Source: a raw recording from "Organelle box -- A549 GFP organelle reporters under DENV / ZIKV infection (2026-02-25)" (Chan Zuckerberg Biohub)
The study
Live A549 human lung adenocarcinoma cells, each well carrying one GFP-tagged organelle marker, were imaged in 3D every 6 h on a spinning-disk confocal in two uninfected wells, a Dengue-infected well and a Zika-infected well.

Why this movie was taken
It is one field of uninfected control well B2, from 18 uninfected fields (wells A2, B2), 9 Dengue and 9 Zika fields with this marker. The collection allows organelle markers to be compared with and without infection; this field was not chosen for what it shows. Left, grey: GFP-tagged MAP1LC3B, a marker for autophagosomes, as a maximum projection that may not span the cells' whole depth; gamma 0.7, fixed contrast, brightest parts can saturate. Right, grey: label-free phase reconstructed from brightfield, one plane. 0.352 µm per pixel. Only 4 frames, at 0, 6, 12 and 18 h after the first; no virus in this well. Cells can move, divide or detach unseen between frames. No correction for bleaching, drift or focus was added. Machine-predicted nucleus and membrane channels are not shown. Fields of one well may overlap and are not independent replicates.

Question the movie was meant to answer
How are GFP-MAP1LC3B signal and cell appearance distributed in uninfected cells, and do they change over 18 h, as a baseline for the infected wells?

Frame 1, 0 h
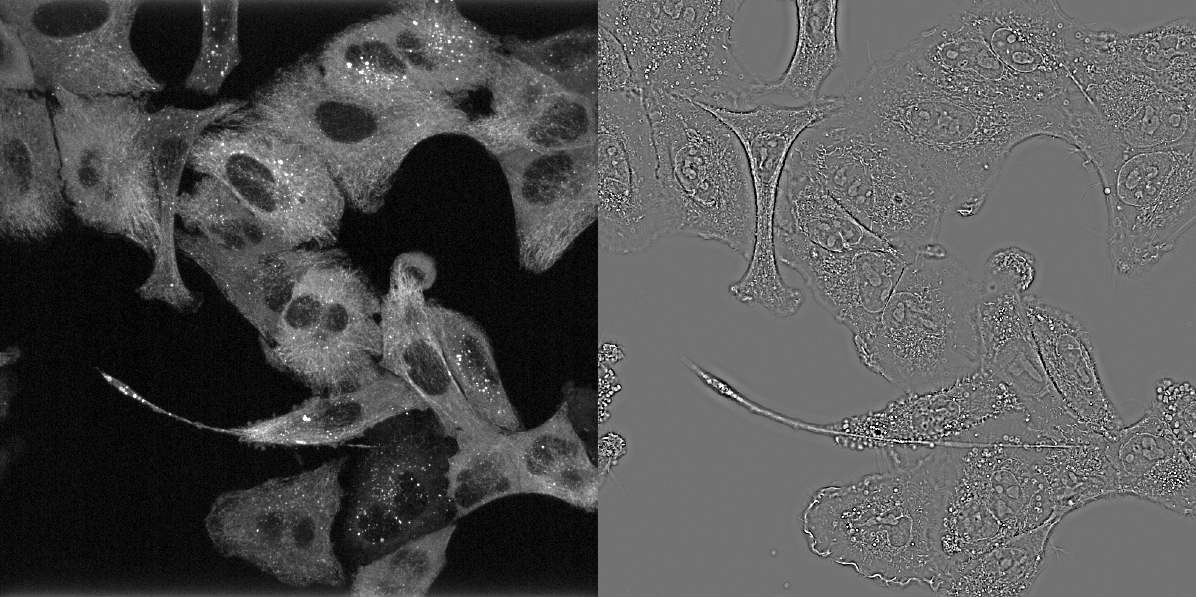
These A549 lung carcinoma cells carry GFP-tagged LC3B, which moves between two pools. Most LC3B is normally soluble or bound to microtubules; when autophagy starts, part of it is coupled to lipid on forming autophagosomes, which later fuse with lysosomes and are degraded. Puncta therefore report a balance between formation and clearance, not flux alone. Flaviviruses such as Dengue and Zika are known to alter autophagy, so this uninfected well shows what growing cells do without virus.

The cells now look healthy and subconfluent, covering about 60% of the field, with basal, uneven autophagy. Most LC3B is diffuse in the cytoplasm or lies along fine fibres that radiate toward the cell edge, probably microtubules. Nuclei stand out as dark ovals, although in COS-7 and HeLa cells GFP-LC3 is enriched in the nucleus (PMC2843706). Bright puncta, probably autophagosomes or autolysosomes, crowd beside the nucleus in a few cells and are sparse in others. One cell low in the field has roughly a third of its neighbours' diffuse LC3B but many puncta, which could mean more lipidation or simply lower expression. This dim cell also holds two nuclei, each with its own outline and nucleoli in phase, probably left by a failed cytokinesis, fusion or a recent division.

Phase shows spread cells with nucleoli, a ruffled free edge on one cell, and an elongated cell whose long tail carries bright LC3B spots. The tail seems to run on as a straight thread beneath the cell body to the cells on its other side, so it is probably a process stretched between two attachments.

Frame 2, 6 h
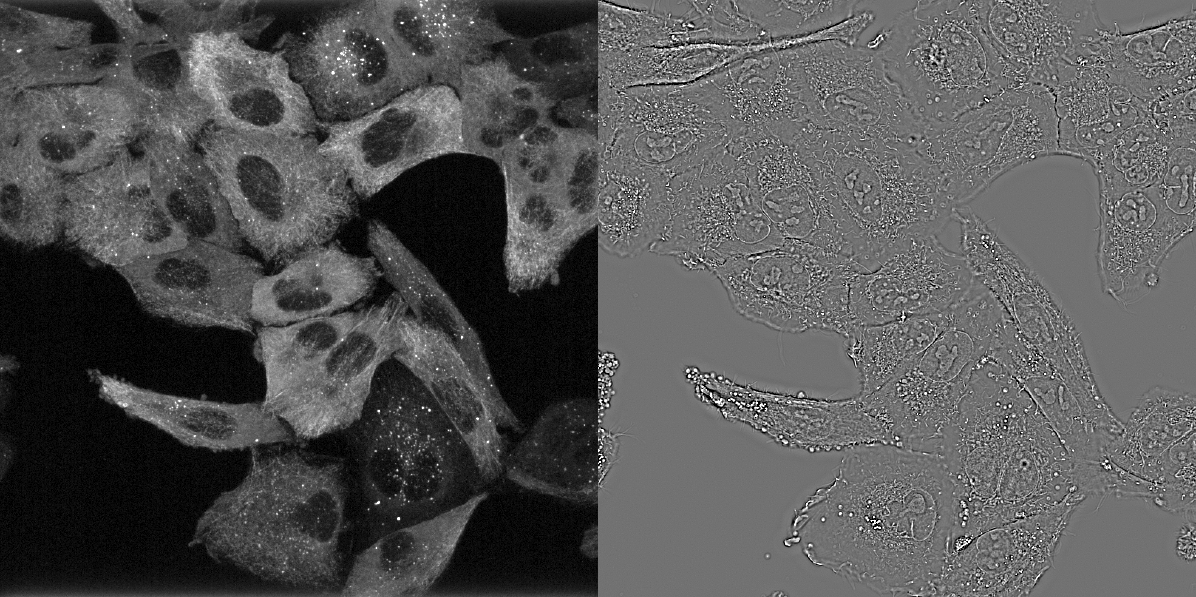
The cells have mainly moved and changed shape, while autophagy stays at a basal level that differs from cell to cell. The cell with the long tail has become a thicker spindle with one nucleus: the tip stays almost where it was, but the nucleus now lies about 47 µm from it instead of 87 µm. If this is the same cell, its body moved into the process, and the straight thread that ran to the cells behind it is gone. That fits release of the rear attachment and contraction toward the anchored tip, so the "tail" behaved more like an anchored leading arm than a trailing remnant. Neighbours have rearranged so much that most cannot be matched across six unseen hours.

The dim, puncta-rich cell is still recognisable by its two nuclei lying side by side, with little diffuse LC3B and puncta gathered around and between them, so its state is sustained rather than a brief burst. That still fits either low expression or more lipidation, and two nuclei after six hours make a just-finished division less likely. The ruffling cell beside it keeps its active edge and now shows more small puncta, about 1.5 times as dense as before, perhaps from new autophagosomes or slower clearance. Elsewhere LC3B remains diffuse or fibrous, and puncta density over all cells is unchanged, so there is no field-wide shift into puncta. Some nuclei near the field's edge are split into several lobes.

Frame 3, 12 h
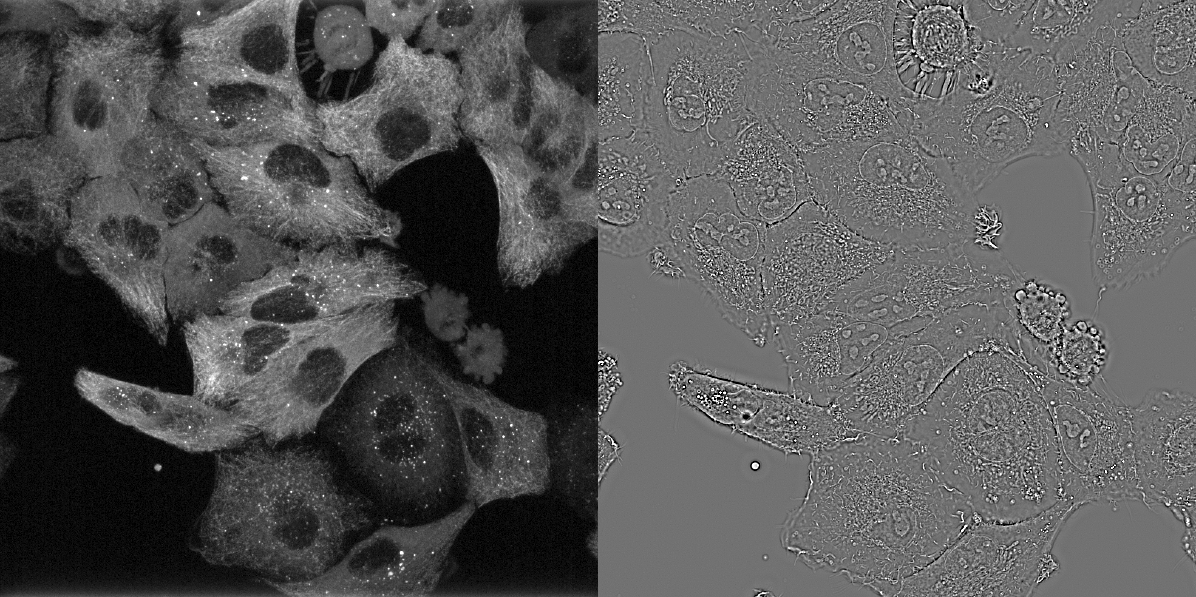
The population is probably proliferating: near the top edge a cell has rounded up, still tethered by radial retraction fibres as in mitosis. Its LC3B fills the body around only a faint dark ring, probably chromosomes gathering after the nuclear envelope broke down. It still carries roughly a dozen puncta, fewer per area than its spread neighbours. Autophagosome formation is known to be repressed in mitosis, but existing LC3 puncta can last about 30 minutes (PMC7138195), so these may be leftovers. Beside the central gap, two small, blebbing round cells of similar size sit together where a thin spindle cell lay at 6 h. They are probably daughters late in cytokinesis, but early apoptosis would also bleb and only their fate can decide.

The formerly long-tailed spindle now contains two nuclei end to end, with a curved cell boundary beside one of them, where one nucleus lay at 6 h. It has either divided unseen or been joined by a neighbour.

Several central cells have puncta beside the nucleus and clear LC3B fibres toward their edges, as other cells did earlier; puncta density and fibre contrast over the whole field have not risen. Autophagosomes are known to travel along microtubules to perinuclear lysosomes, so the position fits inward transport. Other cells remain nearly free of puncta. The dim cell has spread into a rounder shape and keeps its two nuclei, now pressed together and ringed by puncta, while the ruffled cell beside it has a smoother edge.

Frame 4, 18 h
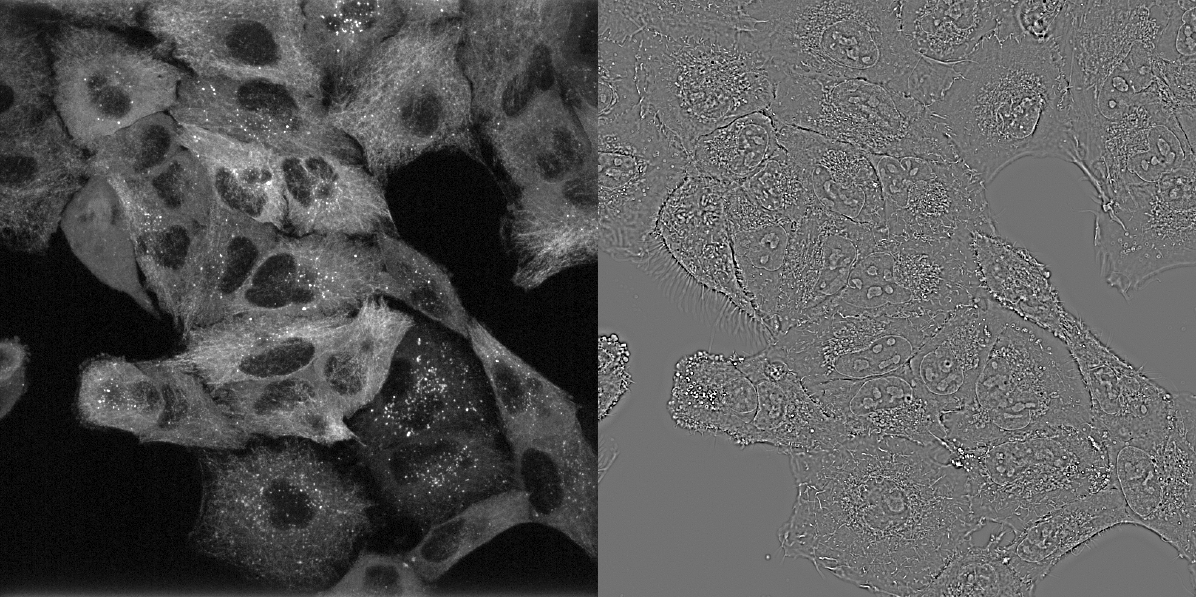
Division continues. At the left free edge a cell with fringing retraction fibres has lost its dark nucleus and almost all puncta; a brighter LC3B zone lies between two small dark masses. This is probably a mitotic cell, with LC3B on spindle microtubules and the dark masses chromosomes. The blebbing pair was most likely finishing cytokinesis too: in its place two spread spindle cells, alike in LC3B level, now meet end to end at a narrow contact along the gap. Both show nuclei, faint fibres and a few puncta, which argues against apoptosis, although the respreading went unseen. The rounded cell at the top edge has also gone, but its daughters cannot be identified. The old spindle is now clearly two cells, the outer one pressing its neighbour's nucleus into a crescent.

Two dim, puncta-rich cells now fill the dim cell's place, and together they cover about the area it covered alone. They could be sisters from an unseen division, each with a share of autophagosomes. But the upper one still shows two dark nuclear areas, so it may be the old binucleate cell with a dim neighbour moved in; another dim cell was near at 6 and 12 h. Puncta are denser here than before, perhaps from new formation or slower clearance.

Two adjacent central cells have strongly lobed nuclei, as others did at 6 and 12 h, with granular organelles and puncta in or near the clefts, so the shape may reflect pressure from the cell centre as well as faulty segregation. Other cells still hold mostly diffuse or fibrous LC3B, so this uninfected baseline is dividing, motile cells with persistent cell-to-cell variation, not a uniform rise in puncta.

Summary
GFP-LC3B moves between a diffuse or fibre-associated pool and lipidated puncta on autophagosomes, so puncta number reflects formation minus clearance. At 0 h these A549 cells were spread and subconfluent, with mostly diffuse or fibrous LC3B and puncta abundant in only a few cells. By 6 h the cells had rearranged, and the long-tailed cell had probably drawn its body toward its anchored tip; by 12 h two nuclei lay in that spindle, and by 18 h it was two cells. At 12 h a cell tethered by retraction fibres had probably entered mitosis, and a blebbing pair beside the gap was probably finishing cytokinesis. By 18 h two spread spindle cells occupied the pair's place, favouring division over death, and another cell at the free edge was probably in mitosis. Two dim, puncta-rich cells also stood where one binucleate cell had been at 0-12 h, either sisters or the old cell and a neighbour. The system behaved as a motile, proliferating population in which basal autophagy differs among cells; the steps between frames went unseen.

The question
The movie answers this partly. All four frames show LC3B mainly diffuse or fibrous in the cytoplasm, usually with darker nuclei, and puncta varying strongly among neighbours. Counted over all cell area, puncta stayed near 4 per 100 µm² at every time, and fibre contrast did not change, so nothing shows a shift into puncta. Two other uninfected fields, one from each control well, showed no rise either. Cells covered about 60% of the field at 0 h and 74% at 18 h, and their appearance changed through migration, shape change and probable division (12 and 18 h), without clear widespread death. Changing cell membership and a projection of uncertain depth limit any trend. These few fields cannot define the baseline, and puncta alone cannot give autophagic flux.

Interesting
1. The dim binucleate cell kept many puncta for 12 h, and two similar cells followed. Low expression may make puncta stand out, or high lipidation may deplete the soluble pool; if it divided, the state was passed on. Persistence is fairly sure, kinship is open because the upper cell still shows two dark nuclear areas. Frequent imaging, a lipidation-deficient LC3B (G120A) and bafilomycin would test this.

2. The probable mitotic cells differ in puncta: the rounded cell at 12 h keeps about a dozen, the one at 18 h almost none, and the blebbing pair shows none clearly, while its probable daughters have some. Autophagosome formation is known to stop in mitosis, and LC3 puncta outlive their formation by about 30 minutes (PMC7138195), so time since mitotic entry could explain the difference. Tall rounded cells may also lie partly outside the projection; the pair looks dimmer than its spread neighbours. Confidence is low. Imaging every few minutes in full 3D, with a chromosome marker and an early marker such as ATG13 or WIPI2, would separate these.

3. Nuclei with strong lobes appear at 6, 12 and 18 h, and one cell stays binucleate from 0 to 12 h. Segregation or cytokinesis errors, or pressure from organelles at the cell centre, could produce them. The shapes are clear, the cause is not. DNA, lamin and centrosome labelling with lineage tracking would tell, and could show whether such cells carry more puncta.

